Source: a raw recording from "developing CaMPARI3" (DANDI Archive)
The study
CaMPARI is a fluorescent calcium sensor that violet light converts permanently from green to red while calcium is high. Its fluorescence also dims reversibly on binding calcium, the opposite sign to GCaMP. Candidate variants and CaMPARI1 were expressed in mice with viral vectors and compared by two-photon imaging of living visual cortex.

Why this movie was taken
It is one of many recordings made to compare variants. Mouse phpV15-1 (P60) received CaMPARI1 variant 15 by retro-orbital injection of a PHP.N-capsid virus. Imaging is at 950 nm, 150 µm deep by the recording's name, during visual stimulation of unstored type and timing. Left: fluorescence, darker when calcium rises. Right: same area, fall below each pixel's 85th percentile in noise units, so dimming is white. The 59.6 s clip has 150 frames, 0.4 s apart, each averaging 12 raw frames from the end of the recording. It is a smoothed 172x172 px crop of a 512x512 field, enlarged 2-fold; place and time were chosen using the authors' traces, so not a random sample. Motion and bleaching are uncorrected; flickering mottle is noise, and movement, bleaching, stray light or vessel shadows can also show. Scale not recorded; orientation may be rotated or mirrored.

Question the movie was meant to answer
Does this variant's fluorescence change during visual stimulation and, if so, where and when?

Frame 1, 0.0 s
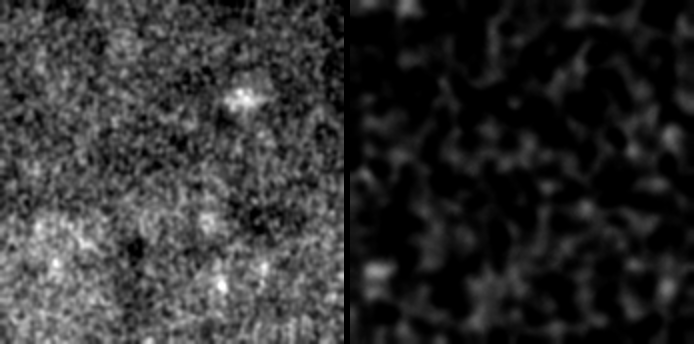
Neurons about 150 µm below the surface of this mouse's visual cortex, probably in layer 2/3, carry CaMPARI1 variant 15, delivered through the blood by a PHP.N-capsid virus. When a visual stimulus drives such a neuron, spikes open voltage-gated calcium channels and calcium binds the sensor's calmodulin, which then grips its partner peptide and reversibly dims the fluorescent protein. Pumps and exchangers subsequently clear the calcium, and fluorescence should recover. Permanent conversion needs violet light as well as calcium, so under 950 nm imaging alone a response should be a transient darkening. The experiment asks whether this variant dims visibly in living cortex, in which cells and for how long.

Sensor fluorescence comes mostly from a diffuse, grainy felt, probably neuropil of intermingled dendrites and axons, with one compact bright body and a few smaller ones that could be somata, thick processes or autofluorescent deposits. Darker gaps may be vessels or unlabelled cells. Faint dimming is scattered across the whole field, slightly stronger in a few small spots, but none outlines a cell. This frame is noisy, so it cannot show whether the neuropil is mildly calcium-loaded or near its calcium-low state, and whether a stimulus is on is unknown.

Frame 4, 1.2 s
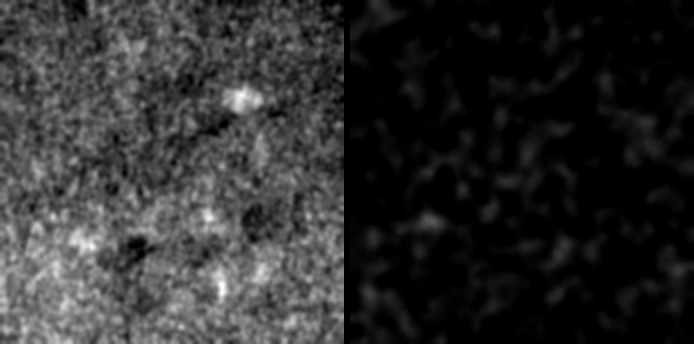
The neuropil brightens by about one per cent within a second, and the faint dimming scattered through it thins out across the field. The few stronger spots fade without ever outlining a cell, and one weak patch left in the lower neuropil is no larger than the surrounding mottle. Calcium clearance after weak, widespread activity would brighten the sensor like this, but so would returning excitation or less light absorbed by blood. The opening frame is also grainier; noise adds speckle but cannot raise the average of the whole field, so it explains only part of the change.

The compact bright body keeps its brightness, so it gives no sign of a calcium rise. Averaging out of that extra noise makes other landmarks easier to see: an oblique dark streak beside the body, probably a small vessel; a dark gap beside the brightest cluster of the lower neuropil; and a broader, fainter gap farther along. Either gap could be a vessel or a sensor-free cell body. No stimulus-like response has appeared.

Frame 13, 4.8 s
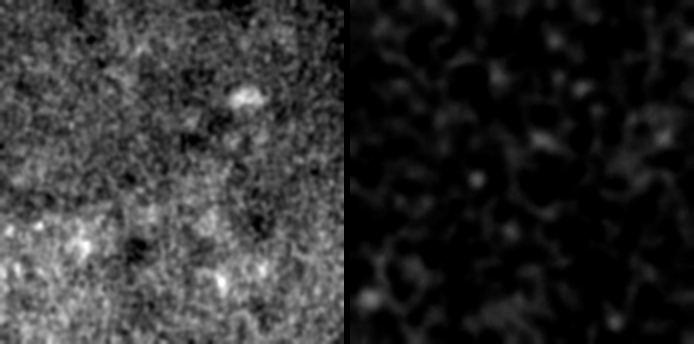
The neuropil brightens further, then enters a weak, field-wide dimming, while no neuron gives a convincing calcium response. Fluorescence is highest at about 2.8 s, falls by nearly two per cent by 4.0-4.4 s and stays low at 4.8 s. Many axons and dendrites taking up calcium together could do this. So could absorption by extra blood: in mouse visual cortex, two-photon signals from GFP, which does not sense calcium, also fell during drifting gratings (PMC12119086).

The tissue holds still through this change. The gaps, the oblique streak and the bright process in the lower neuropil flicker in outline, but no more than noise produces, so there is no sign of a focal shift. A few small round spots of dimming appear by 4.8 s. They could be brief calcium rises in dendrites or axons, but they are isolated, none fills a cell body, and brightening flecks of equal strength occur by chance. The compact bright body stays bright.

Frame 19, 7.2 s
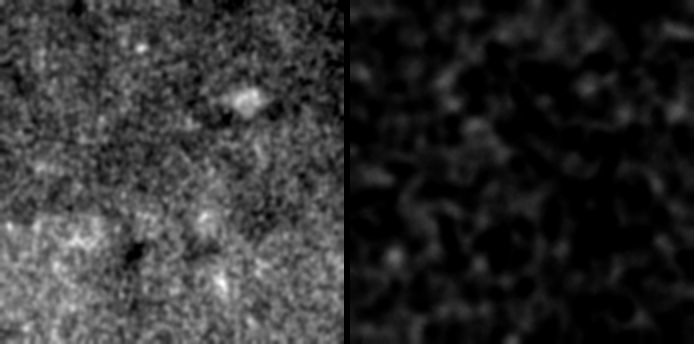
The neurons remain without a convincing calcium response, and the neuropil holds the weak dimming it entered about three seconds earlier. Field-wide fluorescence is nearly level from 4.8 to 6.8 s, then slips slightly at 7.2 s, which may open a further fall. The small round dimming spots seen at 4.8 s fade, while another in the lower neuropil strengthens by 6.8 s and persists at 7.2 s. A brief calcium rise in a dendrite or axon could do this, but the spot is isolated, faint and within the strength that noise reaches.

The compact bright body brightens until about 6.0 s and then returns to its usual level by 6.8-7.2 s. Falling and then rising calcium could produce that sequence, but the swing is little larger than the body's ordinary fluctuation and it never drops below baseline in any lasting way. The tissue does not move appreciably, so displacement is not needed to explain it, and the flickering of neighbouring processes and gaps carries no clear sign of activity.

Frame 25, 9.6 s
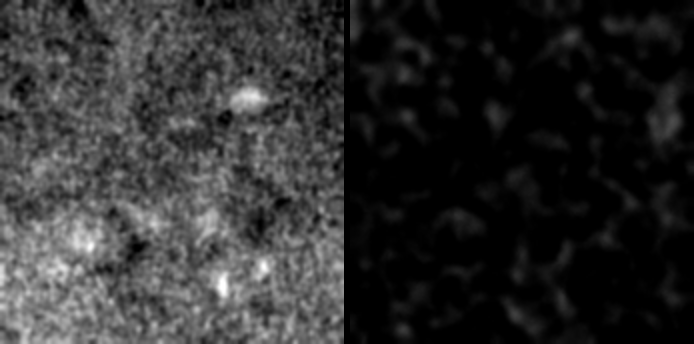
The neuropil dims weakly across the whole field, then recovers, the deepest shared change so far. Fluorescence falls by a further one to two per cent to a trough at 7.6-8.0 s, then climbs past its earlier level by 9.6 s. Many axons and dendrites activated together could do this, with pumps and exchangers then clearing calcium. Yet no soma is outlined, and the compact body keeps most of its contrast with its surroundings, dimming about as little as everything else. That proportionate fall would equally fit blood absorbing light or a small drop in excitation; GFP, which ignores calcium, falls in visual cortex during gratings (PMC12119086).

The tissue stays within a fraction of a process width of its place, so movement is a weak explanation for the trough. As the rest recovers, an elongated patch of dimming appears to one side of the compact body and small processes flicker. The patch could be calcium entry into a neurite, but it is no stronger than chance fluctuation.

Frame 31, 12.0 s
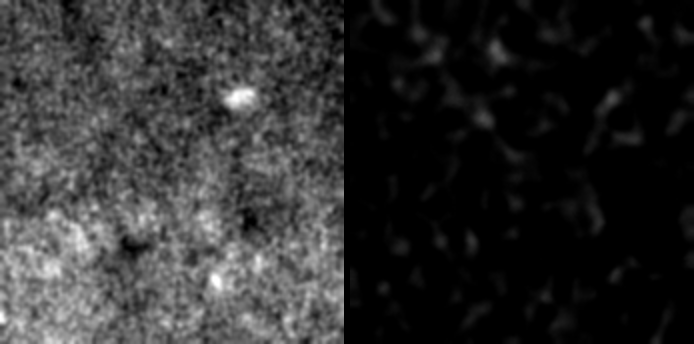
The neuropil sits in a quiet, calcium-low-looking state, and the tissue slides sideways for the first time. Field-wide fluorescence climbs steadily to 12.0 s and little dimming remains, so no neuron or shared response is evident. The elongated patch beside the compact body fades by about 10.4 s without spreading, and nothing separates it from noise.

Between 11.2 and 12.0 s the compact body and the rest of the tissue shift together by about an eighth of the body's length, probably from posture or brain motion in the living mouse. Weak dimming at 12.0 s lies along the edge the body has just left, as displacement predicts. The body itself is slightly brighter than before, so this sideways shift alone does not imitate a calcium response over the whole body.

A neighbouring process in the lower neuropil fades by 11.2 s and partly returns, perhaps also carried by the motion. A few spots strengthen in the upper neuropil at 12.0 s, but a single frame cannot establish a response.

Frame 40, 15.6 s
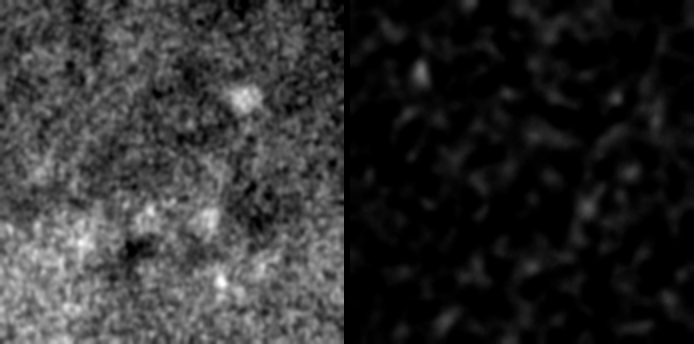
The tissue slides back to its earlier position by about 13.6 s, and the neurons still give no convincing calcium response. The image softens slightly around 12.8 s as this happens, so a little depth motion may accompany the sideways return. The compact body's contrast falls a little at 13.2-14.0 s and then recovers; a small calcium rise is possible, but the drop barely exceeds its usual fluctuation and it follows directly on the movement.

The neuropil dims faintly at 13.6-14.0 s, brightens by 14.8 s and begins to fade again at 15.6 s. Shared activity or slow changes in blood volume could both do this, and the swings stay below one per cent or so.

The gaps, the bright process and the cluster in the lower neuropil change outline from frame to frame, but within noise once the tissue is back in place. The upper-neuropil spots from 12.0 s do not persist. A different small spot appears at 15.2 s and strengthens at 15.6 s; it could be local calcium entry, but chance alone produces spots this strong.

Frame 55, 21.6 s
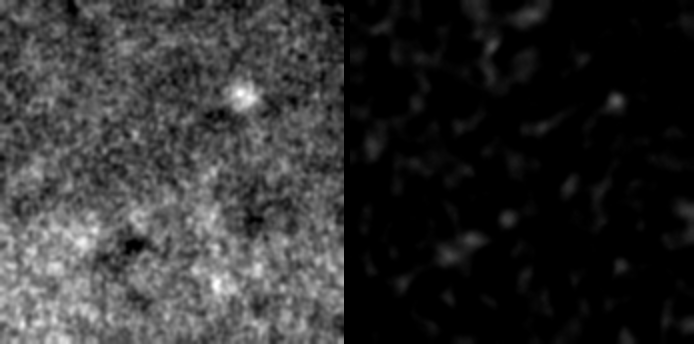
The neuropil passes through two weak dim-and-recover cycles, and then the tissue starts a new excursion; no neuron gives a cell-wide response. Field-wide fluorescence dips by one to two per cent near 16.4 s and again, slightly less, near 19.2 s, recovering within a second or two each time. Loosely synchronised calcium entry in axons and dendrites could do this, as could changing blood volume; the tissue is still during both dips, so movement does not explain them.

The compact body brightens modestly at about 17.6 s and is back to normal by 18.8 s. The upper-neuropil spot from 15.6 s is gone by 16.8 s, and a small patch in the lower neuropil at 17.6-18.4 s outlines no cell and is no stronger than noise.

From 20.8 s the whole tissue slides in the same direction as at 12.0 s, and by 21.6 s it has moved by a little more than an eighth of the body's length while fine structure begins to blur, suggesting some depth change too. Dimming at 21.6 s touches the edge the body has just left, which displacement explains better than activity.

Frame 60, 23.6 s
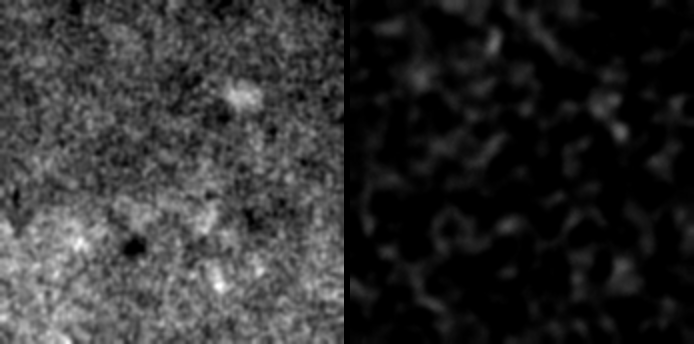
The tissue reaches the far point of its largest excursion, and only as it turns back does the neuropil begin to dim together. The whole field slides until about 22.8 s, by nearly a fifth of the compact body's length, and fine structure is blurriest at 22.4-22.8 s, so the brain has probably shifted in depth as well as sideways. By 23.6 s it is returning and looks sharper.

The compact body loses part of its contrast at 22.4-22.8 s and dimming spreads from its edge onto it. Calcium entry is possible, but the loss coincides with the greatest displacement and blur and then levels off, so movement is the likelier cause of this stage.

Neuropil dimming multiplies from about 22.8 s and covers much of the field by 23.6 s, so far no stronger than the dip near 16.4 s and without outlining a soma. Many axons and dendrites taking up calcium together could do this, as could absorption by increased blood volume. Whether dimming grows further as the tissue moves back would separate activity from displacement.

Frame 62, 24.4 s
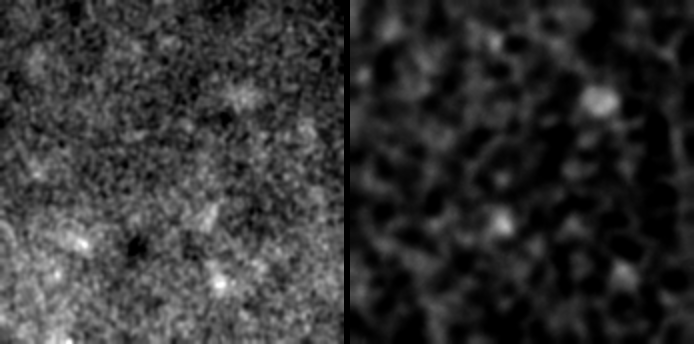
Two separate cell-sized structures and the neuropil now give the strongest candidate calcium response so far. The compact body falls to about 60% of its usual contrast with its surroundings, with dimming filling most of it. At the same time a patch of fainter, diffuse sensor beside the dark gap dims, and shared dimming becomes nearly field-wide. Voltage-gated calcium entry during spiking could do this if both are somata or thick processes, with simultaneous input activating the surrounding axons and dendrites.

The tissue is still displaced but has moved back halfway. At the same displacement about three seconds earlier the body was at normal brightness, so sideways movement is not enough to explain its dimming. A weaker spot next to the second compact process also strengthens.

The bright process nearby stays bright, so a uniform drop in excitation does not account for the local changes, although light loss could contribute to the field-wide part. A depth shift affecting only some structures remains possible. Recovery in place over the next seconds would favour calcium.

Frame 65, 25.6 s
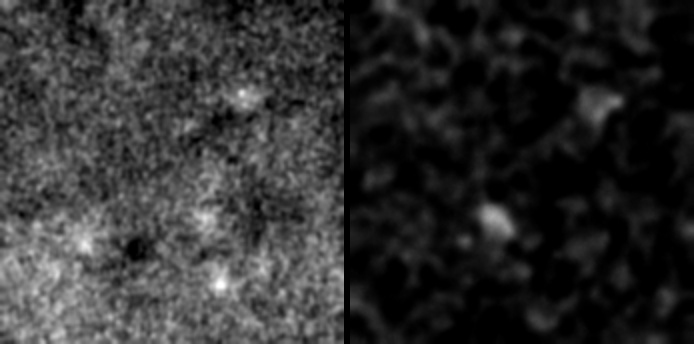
The compact body begins to recover from the candidate calcium response while the second structure stays fully dimmed. The body reaches its minimum at 24.8 s, about half its usual contrast, and by 25.6 s has regained nearly half of the loss. The neuropil follows the same course: field-wide fluorescence is about 3% down at 24.8 s and partly restored at 25.6 s, and the small spot near the second compact process fades too. Closing calcium channels, with pumps and exchangers removing calcium, could produce this.

The patch beside the dark gap has lost nearly all its contrast with the surrounding neuropil and has not recovered by 25.6 s. It covers about as much area as the body's dimming, so it could be a second, fainter soma. A single uniform change in excitation cannot give the two different time courses; longer activity in another neuron could.

Movement is not excluded. Fine structure softens again slightly at 24.8-25.2 s as the tissue settles back. But blur was stronger at 22.4 s, when the body lost far less, so focus alone does not account for a halving.

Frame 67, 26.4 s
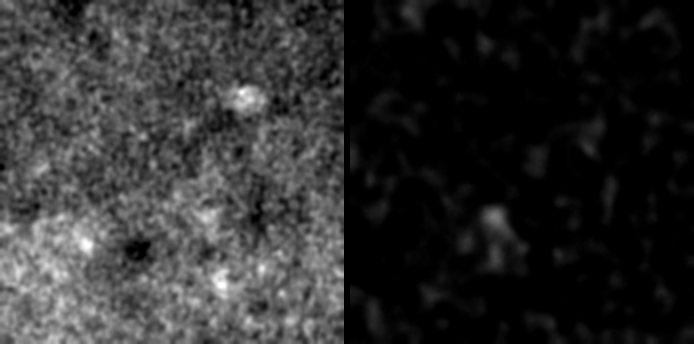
The compact body and the neuropil complete their recovery, so the candidate calcium response behaves as a transient of about two seconds. The body is mostly restored at 26.0 s and at its usual contrast by 26.4 s, in its original place, while the shared dimming clears with it. Pumps and exchangers clearing calcium, followed by its release from the sensor, would give this return. From its minimum the body recovers half its loss in about 0.9 s, faster than purified CaMPARI1 releases calcium (about 0.29 per second, a half-time near 2.4 s; PMC6202339). This variant or brain temperature might speed release; otherwise part of the fall was not calcium.

The patch beside the dark gap lags: it is still fully dimmed at 26.0 s and has only begun to recover at 26.4 s. By then the tissue is back in position and as sharp as before, so the earlier movement does not readily explain it. The dimming stays beside the gap, with only a faint tail along the gap's flank, rather than spreading onto it. Prolonged activity in a separate neuron is now the most natural reading.

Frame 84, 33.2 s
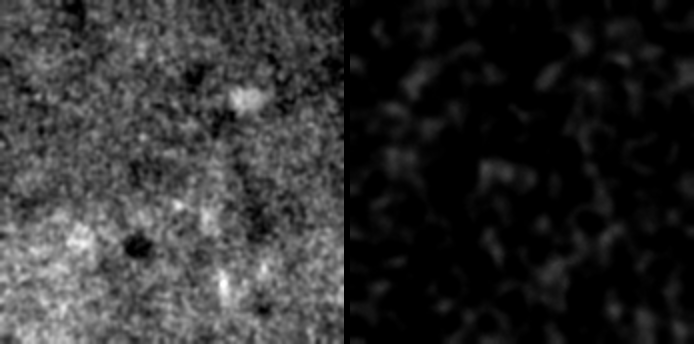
The second cell-like patch recovers, the neurons and neuropil settle into a quiet stretch, and the field then begins to dim weakly again. The patch beside the dark gap is half restored at 26.8 s and back to normal by about 28.0 s. Once recovery starts it runs about as fast as the body's did but more than a second later, so longer calcium entry fits better than slower clearance. Field-wide fluorescence returns to its level before the event and little dimming remains from 28.0 to 30.8 s. The compact body stays bright throughout, which fits cleared calcium and argues against bleaching.

From 31.2 s faint dimming spreads through the neuropil, eases a little near 32.4 s and covers much of the field by 33.2 s. Shared activity in axons and dendrites is possible, but the compact body loses only some peak brightness, unlike at 24.4 s. The tissue stays in place, so blood absorbing more light is a better alternative than movement. Small processes and gaps flicker only as much as noise allows.

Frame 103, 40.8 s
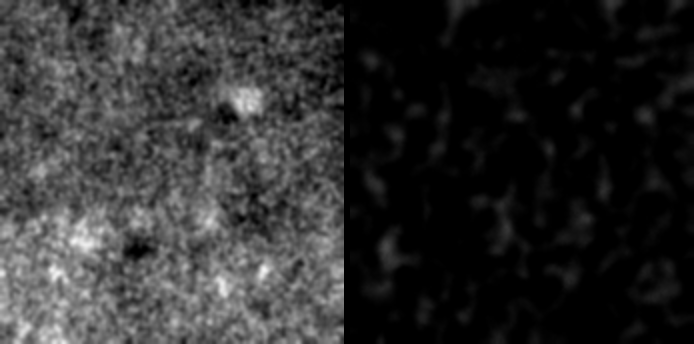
The neuropil completes another weak dim-and-recover cycle and starts a new one, while the neurons show no cell-wide calcium response. The shared dimming is deepest at about 33.6 s, thins by 34.4-35.6 s and is nearly absent at 36.8-37.2 s; faint patches return across the field from about 38.0 s and remain at 40.8 s. Recovery to a level at least as bright as before argues against bleaching. Loosely synchronised activity in many axons and dendrites could produce such swings, but they amount to one or two per cent and barely exceed the mottle. Slow blood-volume changes would fit as well.

The compact body stays bright and does not repeat its behaviour at 24.4 s. It loses a little contrast near 40.0 s and regains it by 40.8 s, which is within its ordinary fluctuation.

The tissue now stays in place, so drift is a poor explanation for these cycles. Narrowing of a gap and fading of a small process do not exceed noise. One patch beside the lower bright cluster at 40.8 s is likewise too weak and isolated to call calcium entry.

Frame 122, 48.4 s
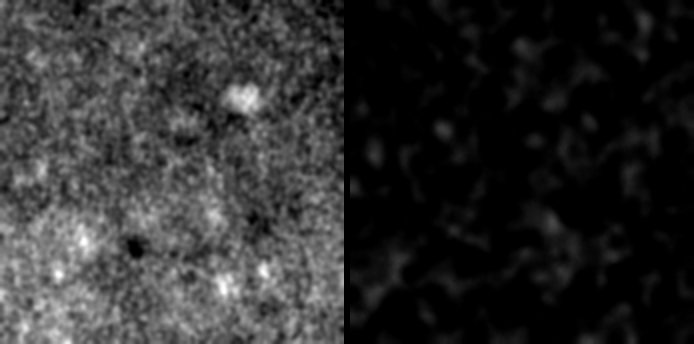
The neuropil completes another weak dim-and-recover cycle and may be starting the next, still without a cell-wide neuronal response. The shallow dimming that began near 38 s reaches its low at 42.4-42.8 s and clears by 44.0 s. The field then brightens to its highest level so far at 47.2 s, and faint patches return at 48.4 s.

Troughs near 8, 16.4, 24.8, 33.6 and 42.8 s are spaced by eight to nine seconds. Repeated visual stimulation could pace axons and dendrites this way, but spontaneous vasomotion near 0.1 Hz (PMC11023696) could also modulate light absorption. Dips near 4, 13.6 and 19.2 s fall off the pattern, and the one at 19.2 s is almost as deep as the one at 16.4 s, so the rhythm is tentative.

The compact body stays bright, so its dimming at 24.4 s is not repeated with each cycle. The patch beside the lower bright cluster is gone by 42.0 s as the cluster brightens for about a second. Falling calcium would brighten the sensor, but no clear dimming preceded it and comparable flecks occur by chance.

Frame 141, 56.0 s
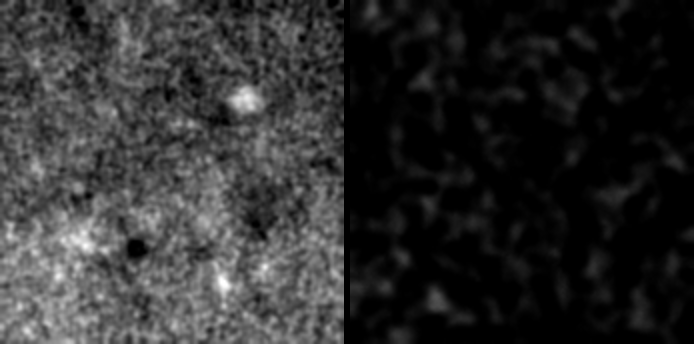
The neuropil completes the dimming begun at 48.4 s and starts another, again without a cell-wide neuronal response. Faint dimming is deepest near 50.0 s, most densely around the lower bright cluster, thins by 52.0 s and is almost absent at 52.8-54.0 s; patches cover the field again by 55.6-56.0 s. These troughs keep roughly to the earlier spacing and add modest support to the tentative rhythm. Without stimulus times, they cannot separate paced activity in axons and dendrites from slow vascular fluctuation.

The compact body stays bright in both episodes and is if anything a little brighter than at the start, so the candidate response at 24.4 s remains unrepeated and bleaching is not evident. Faint dimming near its flank at 56.0 s is no stronger than the mottle.

The tissue holds its position and sharpness throughout. The bright cluster and the dark gap beside it change outline from frame to frame, but only as much as noise produces, so they report neither movement nor activity.

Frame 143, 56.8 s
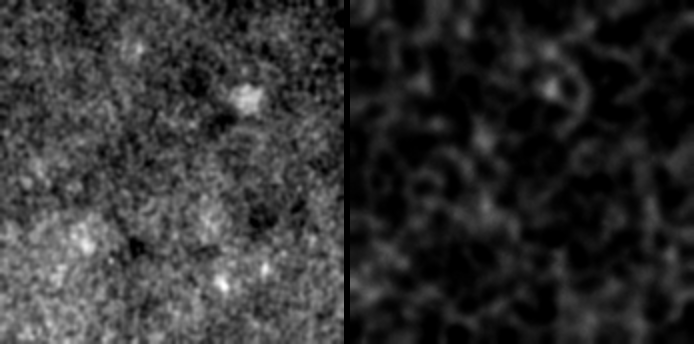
The neuropil sharply deepens the shared dimming that began by 56.0 s, to one of the three lowest levels of the recording, without a convincing response in any single cell. Field-wide fluorescence falls by nearly two per cent in under a second. Synchronous calcium entry into many axons and dendrites could do this; so could blood absorbing more light or a fall in excitation, because the change is shared by the whole field.

Beside the compact body a faint arc strengthens at 56.4 s and by 56.8 s forms a partial ring with a brighter spot on its far side. A ring could be calcium-bound sensor in cytoplasm around a nucleus, but its local strength is well within the background fluctuation and it appears just as dimming patches multiply everywhere. Chance arrangement of the mottle is the simpler explanation. The body itself stays bright.

The tissue remains in place and as sharp as before, so movement does not account for the shared fall. Small changes in the gaps and processes stay within noise.

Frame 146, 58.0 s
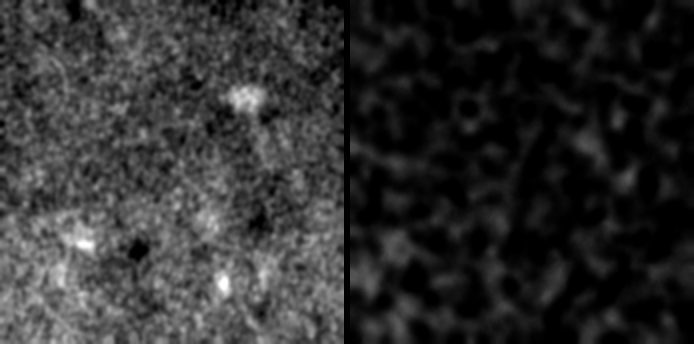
The neuropil stays dimmed: only a small part of the shared fall has recovered more than a second after its deepest point. Field-wide fluorescence rises slightly from 56.8 s to 58.0 s but remains about two per cent below its level near 54 s, and dimming patches still cover the field. Sustained activity in axons and dendrites could hold the signal down, but a lasting increase in blood volume or a drop in excitation fits equally well.

The partial ring beside the compact body breaks up by 57.2 s, and its brighter spot is nearly gone by 57.6 s. Its disappearance while the shared dimming persists shows that it was not part of a lasting response, and its weakness makes a chance pattern likelier than a brief calcium rise.

The tissue shows no displacement or loss of sharpness, so a focal shift explains neither change. The compact body stays bright, leaving its 24.4 s response unrepeated. New faint spots below it at 58.0 s are no stronger than the mottle reaches elsewhere.

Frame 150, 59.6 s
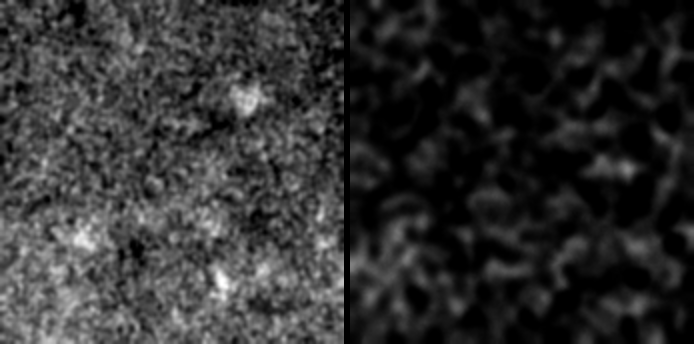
The neuropil ends the recording still dimmed, and no neuron gives a further convincing cell-wide response. The faint dimming at 59.2-59.6 s continues the fall that began near 56 s: field-wide fluorescence hovered about two per cent below its earlier level in between and never recovered. This is longer than the previous weak cycles, which cleared within a few seconds. Persistent blood absorption or lower excitation explains a lasting, field-wide loss as readily as calcium. The last frame is also grainier, as at the start, which adds speckle but does not cause the lower average.

One spot between the compact body and the broad gap holds its place from 58.0 s and gains a second lobe by 59.6 s. Calcium entry into a process is possible, but the spot is no stronger than chance fluctuation and its recovery is unseen.

The tissue stays in place and the compact body stays bright. Its reversible dimming at 24.4 s, together with the patch that recovered later, remains the best, unrepeated candidate. Without stimulus times, this clip cannot establish that the variant reported visual activity.

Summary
Cortical neurons, probably in layer 2/3, carry CaMPARI1 variant 15. Spiking should open calcium channels, calcium-bound sensor should dim, and calcium clearance should restore its fluorescence. Most signal comes from a diffuse felt, probably neuropil, around a compact bright body and sensor-poor gaps.

Two local dimmings stand clear of noise, both in one episode. The compact body fell to half its usual contrast with its surroundings at 24.8 s and recovered by 26.4 s. A patch of similar area beside the dark gap dimmed with it, stayed fully dimmed until 26.0 s and recovered by 28.0 s. The neuropil also dimmed weakly and together, by about one to three per cent, with the clearest troughs near 8, 16.4, 19.2, 24.8, 33.6, 42.8 and 50 s. A last fall near 56.8 s did not recover before the end. The tissue slid sideways twice, at 11-13 s and 21-25 s, the second time with blurring. Elsewhere it held still, and small flickers, including a partial ring at 56.8 s, stayed within noise. Neither field nor body faded steadily, so bleaching is not evident.

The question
The movie answers partly. Fluorescence does fall and recover in two cell-sized places, as calcium transients of about two seconds would predict. The body's dimming overlaps the end of a tissue excursion, but it was of normal brightness at the same displacement earlier and lost far less when blur was greatest, so movement alone is unlikely. The patch is the firmer case, because it stayed dimmed after the tissue had returned and sharpened. The field-wide part is weaker evidence: two-photon signals from GFP, which does not sense calcium, also fall in visual cortex during gratings (PMC12119086). Each local response occurs once, and without stimulus times visual activation is not shown. The clip was chosen to include the clearest dip, and it cannot rank the variant.

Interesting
1. The body and the patch dim together but recover about 1.2 s apart, at similar speeds once recovery starts. Two neurons, one firing longer, would explain this better than slower clearance. Confidence is moderate that both dimmed, low that both spiked. A depth stack, repeated trials and violet light timed to the dimming would test it; violet light should convert them if calcium is high.

2. The body regains half its lost fluorescence in about 0.9 s, whereas purified CaMPARI1 releases calcium with a half-time near 2.4 s (about 0.29 per second; PMC6202339). Variant 15 or brain temperature may speed release, or some of the fall was movement. Measuring the variant's release rate at brain temperature would decide.

3. The neuropil dims roughly every eight seconds. Paced visual input or spontaneous vasomotion near 0.1 Hz (PMC11023696) could cause this. Confidence is low: dips near 4, 13.6 and 19.2 s break the rhythm, and a shallower recording from the same mouse has field-wide swings at least as large without an eight-second repeat. Stimulus times, a dye-filled vessel channel and a calcium-insensitive reference protein would separate the causes.

